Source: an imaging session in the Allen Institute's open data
# A motor cortex neuron that fell silent around licking joins in, for a few minutes, once it controls the water

For eighteen minutes, one neuron in this mouse's motor cortex did the opposite of its neighbours. Most came on together when the mouse licked, and it burst only when licking had long stopped. Then the experimenter gave that neuron control of the water spout. Within a minute it was bursting in the middle of licking, alongside the cells it had avoided. Three minutes later much of this new firing faded.

That reversal is the most striking event in a session governed by two alternating states. In one, most of the recorded cells were active and rewards came in runs. In the other, most were silent and the mouse failed for minutes on end. The core of the active population lasted all session, while single cells joined or left it over a few trials. Several of these never controlled anything, which makes the reversal harder to interpret.

## The circuit and the experiment

The cells lay about 125 micrometres deep in primary motor cortex, in upper layer 2/3, of a six-month-old male mouse. They were excitatory neurons expressing the calcium indicator jGCaMP8s. The experimenter picked 21 of them, which were imaged about 19 times a second. Activity is given here as the percentage rise in fluorescence over a cell's quiet baseline. A burst is a distinct peak more than 50% above that baseline.

The head-fixed mouse sat in a tube. Each trial began with a tone, with the spout drawn back. Whenever one chosen neuron grew brighter than a threshold, the spout stepped closer. If it travelled 6 mm within ten seconds, a lick released water. Every trial ended with a trigger for blue-light stimulation, whose target is not recorded. The next trial waited until the neuron had quietened.

In published work on this task, mice improve over tens of trials, and the chosen neuron raises its activity more than most of its neighbours do (Daie and colleagues, 2026, bioRxiv preprint). That study used a new neuron each session. Here the neuron was changed midway. Cell A controlled the spout for about 18 minutes and earned water on 24 of 73 trials. After an unrecorded pause of about 50 seconds, cell B controlled it for 9 minutes and earned water on 22 of 36. The spout's control signal followed A in the first block (correlation 0.85, against −0.20 for B) and B in the second (0.80, against 0.35 for A). Thresholds were adjusted by hand, so the two success rates are not a fair contest. The mouse's earlier training is unknown.

## Most of the cells switch on with licking

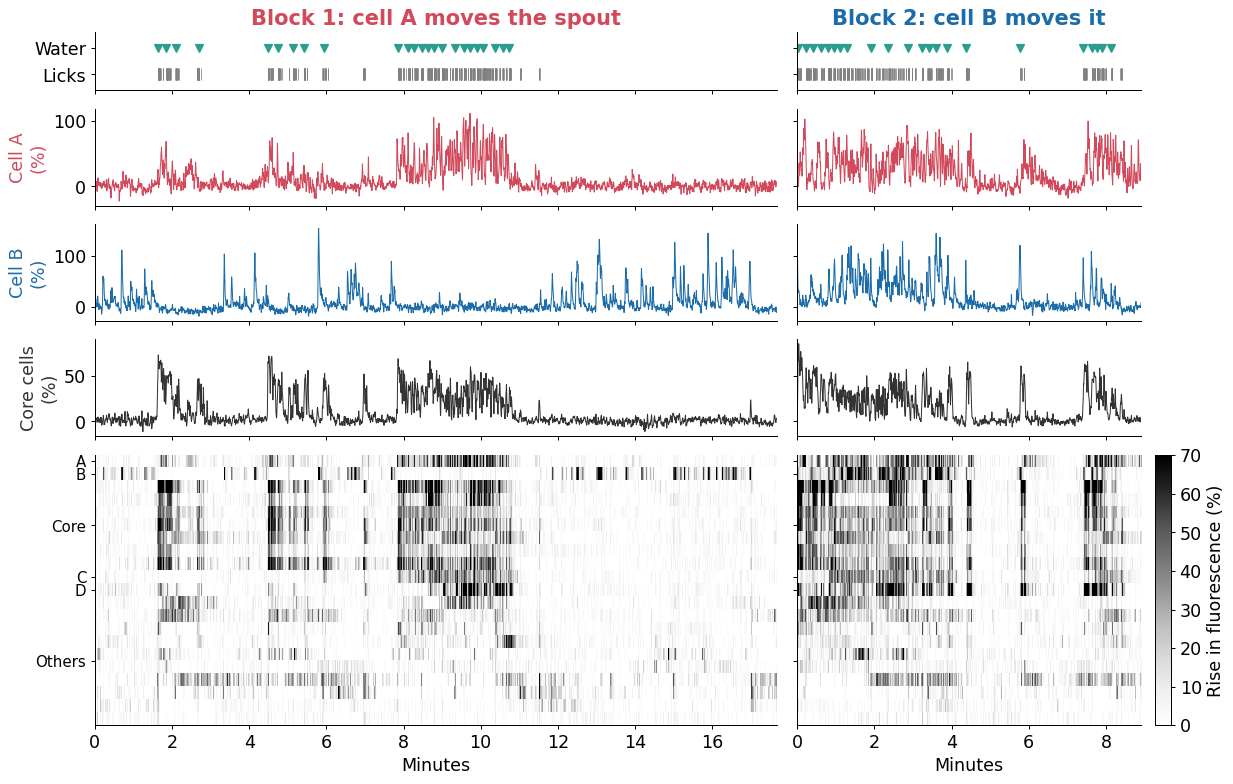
Sixteen of the 21 cells were reliably more active in the second after a lick than in quiet periods, meaning more than ten seconds after one. The same sixteen responded in both blocks, and thirteen rose by at least 10% in both. Four others showed no consistent difference, although two of them burst often.

Seven strongly driven cells, called the core here, responded from the first rewards onward. They averaged 38% during licking in the first block and 37% in the second, against 1% in quiet periods. During nearly three minutes of rest before the task, their average never exceeded 7%. They rose at about the moment the tongue first met the spout and faded within several seconds of the last lick.

Fresh water was not required. When the mouse resumed licking between trials, the core climbed from 18% to 39% in the first block and from 16% to 36% in the second. During five licking bouts on failed trials it ranged from 7% to 33%.

Neither brain movement nor glow from the surrounding tissue accounts for this. Allowing for both changed each cell's response by at most three percentage points in the first block and seven in the second. Four weakly modulated cells shared a brief rise of about 14% at reward, probably background signal, but showed none of the core's sustained activity.

The likely source is a common input tied to mouth movements or the sensations they produce, perhaps amplified by local excitation. Licks registered only when the spout was within reach, and no other movement was measured, so the spout's nearness, posture and arousal could all contribute. Because the cells were hand-picked, 16 of 21 is not an estimate for motor cortex at large.

## Cell B began as a cell of the quiet state

Cell B was the only neuron reliably less active during licking. In the first block it averaged −1% during licking and 13% in quiet periods. It produced 35 bursts, typically peaking at 85%, and none came within 17 seconds after a lick. Had they been scattered at random, about twelve would have fallen in the first ten seconds alone.

Its silence outlasted the activity of its neighbours. Ten to twenty seconds after the last lick the core was essentially back at baseline, yet B averaged only 3%. It reached 6% at twenty to forty seconds and about 15% in the few longer pauses, when it burst three to four times a minute.

B did not rouse the others. After 33 of its 35 bursts the core stayed below 5%.

Local inhibition recruited by the licking population could explain B's silence during licking. A recovery lasting tens of seconds suggests something slower as well, such as arousal gradually subsiding. Both are guesses, since no inhibitory cells were recorded.

## Given control, cell B fired with licking for about three minutes

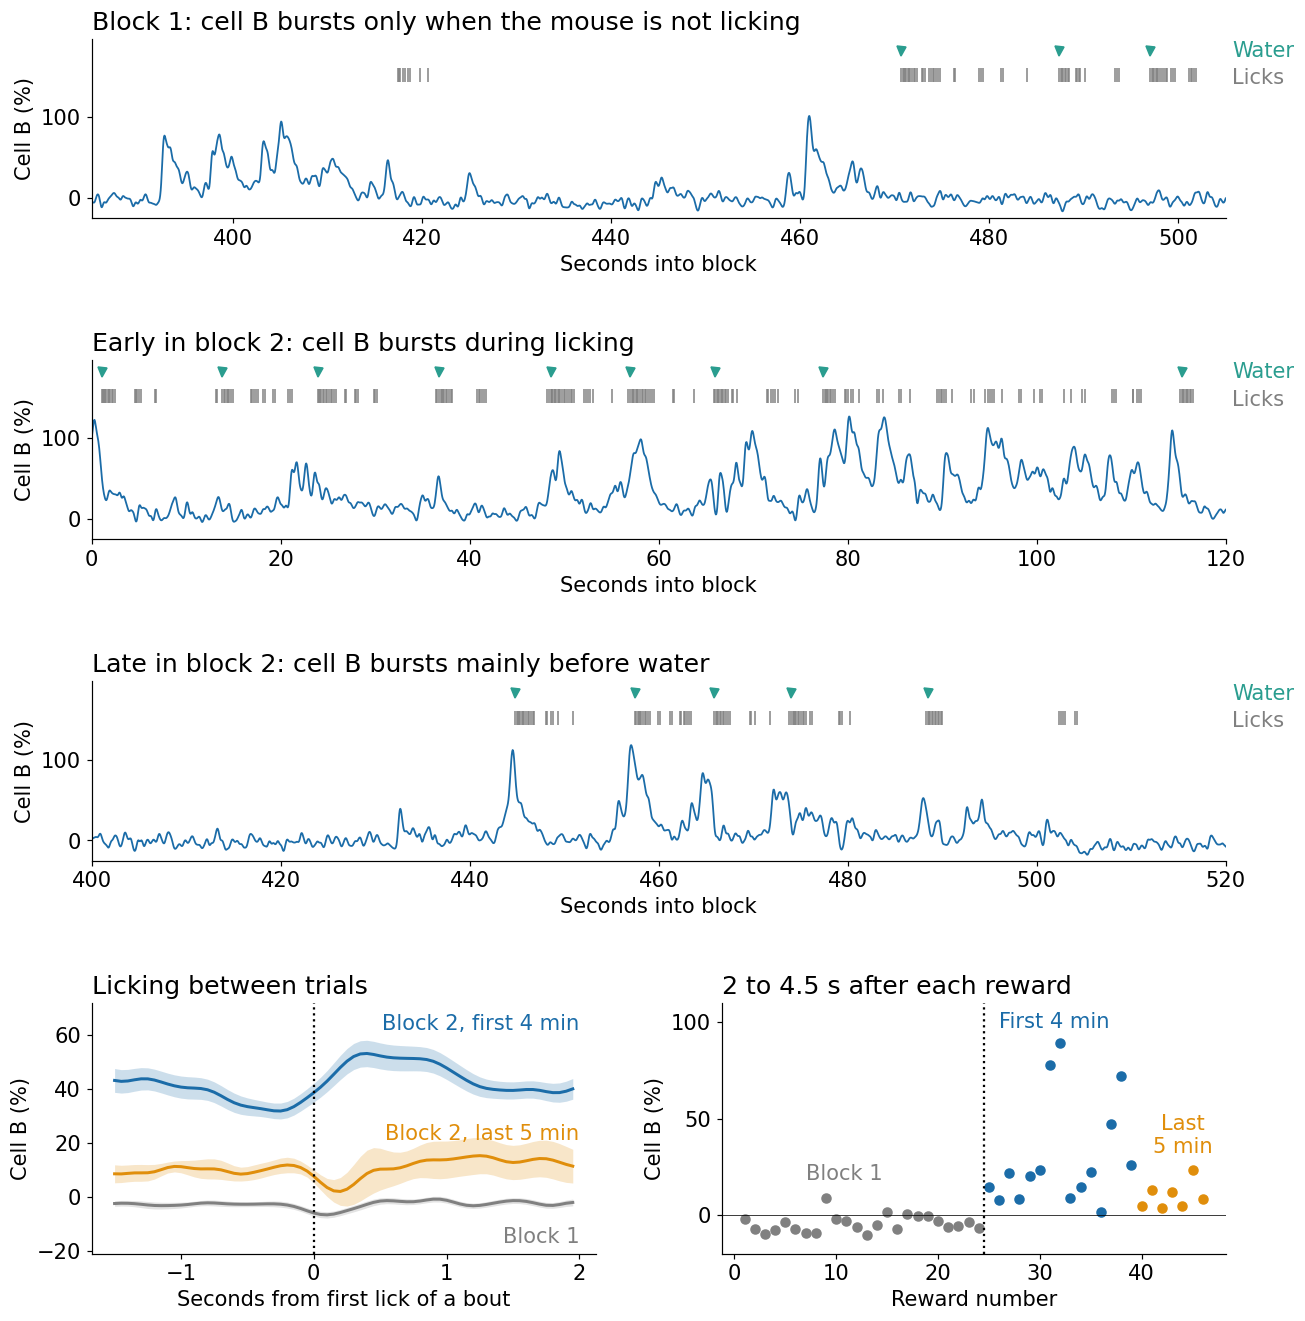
In the second block B averaged 41% during licking. It averaged 1% in quiet periods, partly because these were shorter and its own bursts now ended them. Its correlation with the core went from −0.26 to +0.38, although within the active state it hardly tracked the core from moment to moment (0.08).

Some of this is guaranteed by the task. B now brought the spout in, so its bursts tended to be followed by licking. The informative time is after the water has arrived, when firing earns no more. In the first block B never burst between a reward and the next trial. In the second it did so 29 times, after 10 of the 22 rewards. In a fixed window 2 to 4.5 seconds after water, its activity went from −4% to 24%. When the mouse resumed licking between trials early in the block, B climbed from 35% to 51%, so these were new rises, not just the tail of the burst that earned the reward. In the first block it had stayed at −2%.

The change was quick. B was already mildly raised after the first four rewards, at 13% in that fixed window, so something may have begun during the unrecorded pause. Its first full burst during drinking followed the fifth reward, about 50 seconds into the block. The extra firing even cost the mouse time. Because a trial could not begin until B quietened, three consecutive waits stretched to between 25 and 36 seconds, against a typical six. They held more than half of those 29 bursts.

Most of the change did not last. From the fifth reward to the fifteenth, a span of three minutes, B averaged 54% during licking and 37% in the fixed window. Over the last five minutes, with seven rewards, these fell to 17% and 10%, while the core remained strong. B stayed above its first-block level, but it now burst mainly before water and did not rise with the eight licking bouts between trials.

The surroundings changed little between blocks. In the 4.5 seconds after water the mouse licked about 14 times in both, and the core averaged 37% in both. B's gain over that period, 36 percentage points, was the largest of any cell. Brain movement is an unlikely cause: during second-block licking B averaged 42% when the brain was displaced by less than about a micrometre and 44% when it was displaced by more than two.

One possible mechanism is that reward strengthened the inputs that were active around B's bursts. Successful bursts were followed within about a second by licking and water, so inputs from the licking population would have been well placed to gain. In the hippocampus, single dendritic events can reshape a cell's responses through plasticity that spans seconds (eLife, 2021, 10:e73046). In this task, changes in local motor cortex connections have been measured between sessions (Daie and colleagues). Given the fading, a passing release from inhibition, or a new movement that happened to drive B, fits at least as well.

## Cell A succeeded in a run, then went silent for seven minutes

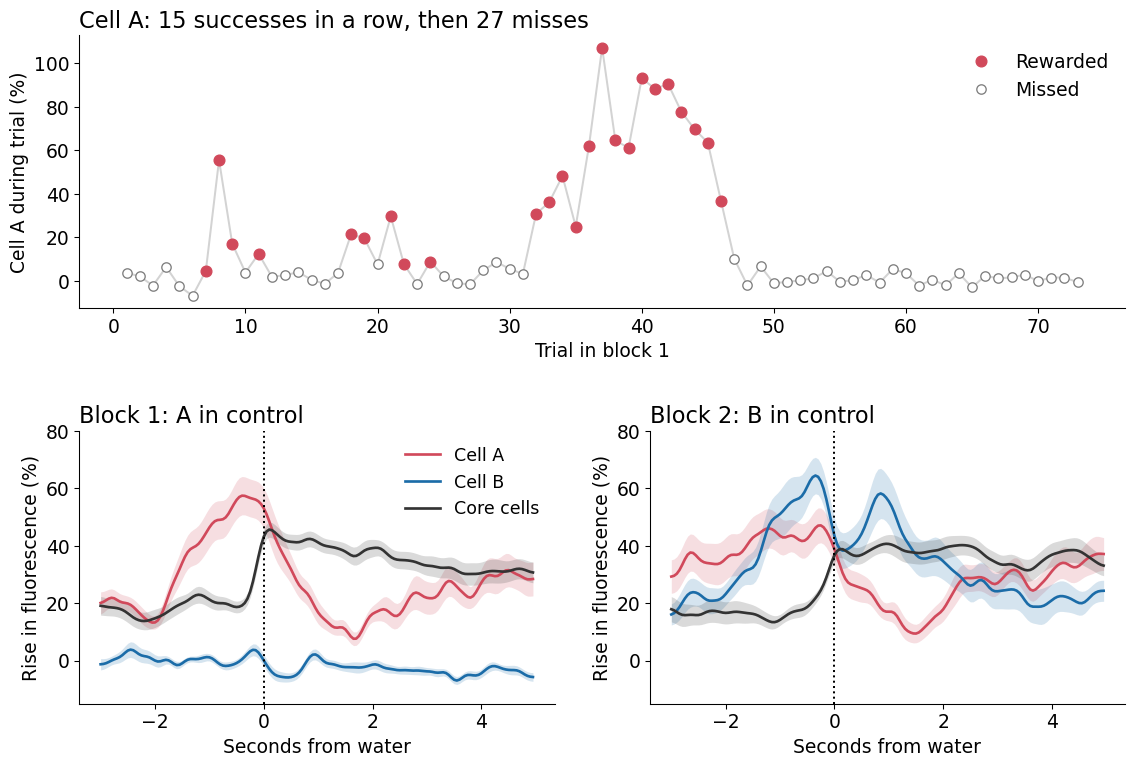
Cell A first looked like a standard case of learning. Its first nine successes were scattered over 31 trials, and the spout took a median of 6.4 seconds to arrive. Then came 15 successes in a row, with a median of 1.2 seconds, at almost the same threshold. A's activity in the second or so before water rose from 23% to 67%, the largest increase among the 21 cells.

Then it failed on 27 consecutive trials. A produced no burst in the last seven minutes of the block, and its activity during those trials averaged 1%, against 64% during the run. The core went quiet with it, and B resumed bursting.

A had not been lost from view. Its baseline ended the block only about 4% dimmer than before the run, and it burst again five seconds into the next block. Lowering the threshold from about 36% to 27% above baseline did not bring success back. Nor was the mouse sated, since it went on to collect 22 more rewards.

Successes came in clusters. Across both blocks, a rewarded trial was followed by another 78% of the time (36 of 46), and a miss was followed by a reward only 15% of the time (9 of 61). None of 10,000 reshuffled trial orders was as clustered. In the first block, A averaged 43% just after the tone if the previous trial had been rewarded, and 3% if it had not.

This suggests a loop that runs through the animal. Water may evoke an active state that drives A, which brings more water. Once the loop breaks, little would remain to restart it. Much of A's apparent learning could therefore reflect entering and staying in that state.

Two observations limit this account. A began to fade while rewards were still arriving, falling through 90, 78, 70, 64 and 37% over the last five successes. The experimenter briefly made the spout about a fifth less responsive around the first miss, but the decline was already under way. And A burst six times during rest before the task, with the core silent, so it has other sources of drive. A slow change in engagement may have ended the run and produced the clustering too.

## Cell A stayed active after it lost control

Although A belonged to the active state, its timing differed from the core's. In the first block it climbed over about two seconds before water, peaked at 57% some 0.4 seconds before delivery, and dropped to 8% about a second and a half afterwards, while the core remained high. It then recovered.

That climb was required by the task, and in the second block little of it remained. A averaged 44% just before water, more than any cell except B, but it was already at 34% two to three seconds before. What persisted was its high activity and its drop, to 9%, while the mouse drank. On trials that followed recent licking, A averaged 57% before water in the first half of the block's rewards and 51% in the second.

The exceptions are revealing. Three times, B burst after more than twenty seconds without licking and brought the spout in alone. A stayed between −9% and 8% before those rewards, so an approaching spout was not enough to drive it. Each time the mouse drank and the core came on. Through the spout, B could now start the active state, which its bursts had almost never done before.

A may reflect trying for or expecting water in an already engaged animal, a drive that pauses during drinking. Because rewards kept coming while A fired, the mouse may have had little reason to abandon whatever drove it.

## Other cells joined or left without ever being in control

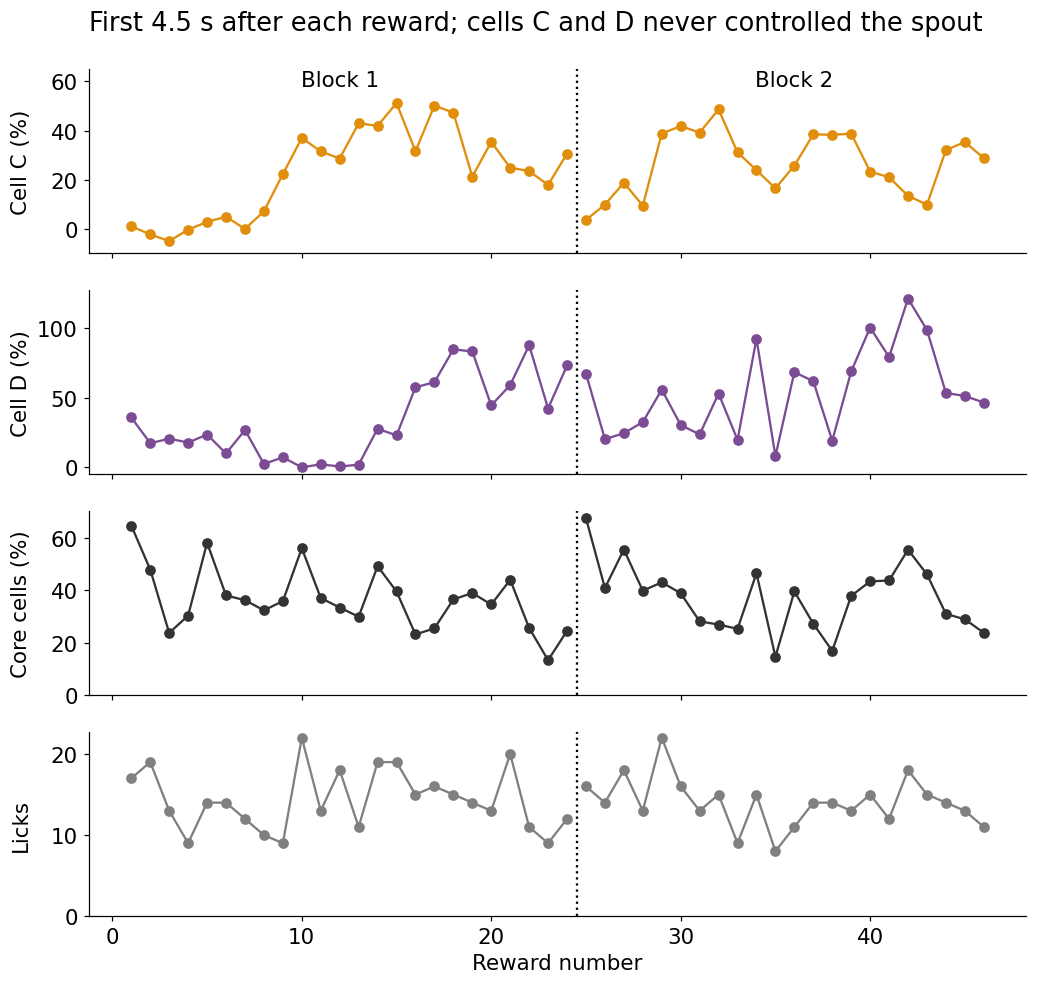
B was not the only cell to change. Cell C was unresponsive after the first eight rewards, averaging 1% over the 4.5 seconds following water. It came on at the ninth and averaged 34% for the rest of the block. Cell D responded modestly at first, fell silent for six rewards and returned far stronger. It averaged 14% over the first fifteen rewards and 66% over the next nine.

These steps came at different times, with about 14 to 15 licks per reward on either side of each. They were not part of a general rise. The core drifted downward across the block, and one of its members halved its response, from 42% to 21%, just as D came on.

Both gains survived the seven-minute silence and the change of controlling cell. In the second block C averaged 27% and D 54%, and the weakened core cell recovered to 39%. C was weak for the first four rewards and returned on the fifth, the same reward after which B first burst during drinking. That may be coincidence, or the two may share an input. Another lick-responsive cell dropped out, from 29% over that block's first eight rewards to 3% over the rest.

C and D changed by 33 and 51 percentage points, about as much as B or more. Rapid recruitment therefore happened here without direct control of the spout. Both cells gained during or shortly before A's successful run, so they may have been reinforced as bystanders, or may follow subtle changes in how the mouse moved. B's case remains special because it reversed sign and did so right at the switch. With other cells also coming and going over minutes, a single switch cannot prove that control caused it.

## The tone did not wake the quiet circuit

On 56 trials that began during quiet periods, none of the 21 cells responded reliably to the tone. Twenty changed by less than 2% on average, and B's 4% rise was inconsistent. This may help explain why failure persisted: the signal announcing a new chance at water gave these cells no useful push. Controlling neurons in this task are normally chosen for weak responses at trial start, so selection may contribute.

## The controlling cell also set the length of the light

The blue-light trigger began about 2.2 seconds after each reward, or as a missed trial ended. It lasted about 2.5 seconds when the controlling cell had been silent, and otherwise between 1.1 and 7.3. It shortened when that cell had fired early in the previous trial and lengthened when it had fired late or between trials, a rule that fitted both blocks closely (correlations above 0.9). The switch therefore handed B the light as well as the spout.

During the trigger after misses, active and silent cells alike dimmed by about 2%, which suggests an optical effect or a slight drop in background activity. The trigger overlaps the fixed window after water, but is unlikely to have driven B directly. It did not excite B after misses, and in the second block B already averaged 43% during drinking, before it began. Whether light reached the brain, or any cell was sensitive to it, is not recorded, so an influence on plasticity cannot be excluded.

## What this session adds

In this one mouse, the success of a single-neuron interface was closely tied to a state shared by most of the recorded cells. That state had a lasting core and a membership that could change within a few rewards, in either direction. Even a cell that had been silent throughout it could join for a few minutes. The tentative reading is that a controlling neuron earns water fastest when it rides on activity that reward already evokes, and that such runs can end abruptly when the shared state lapses.

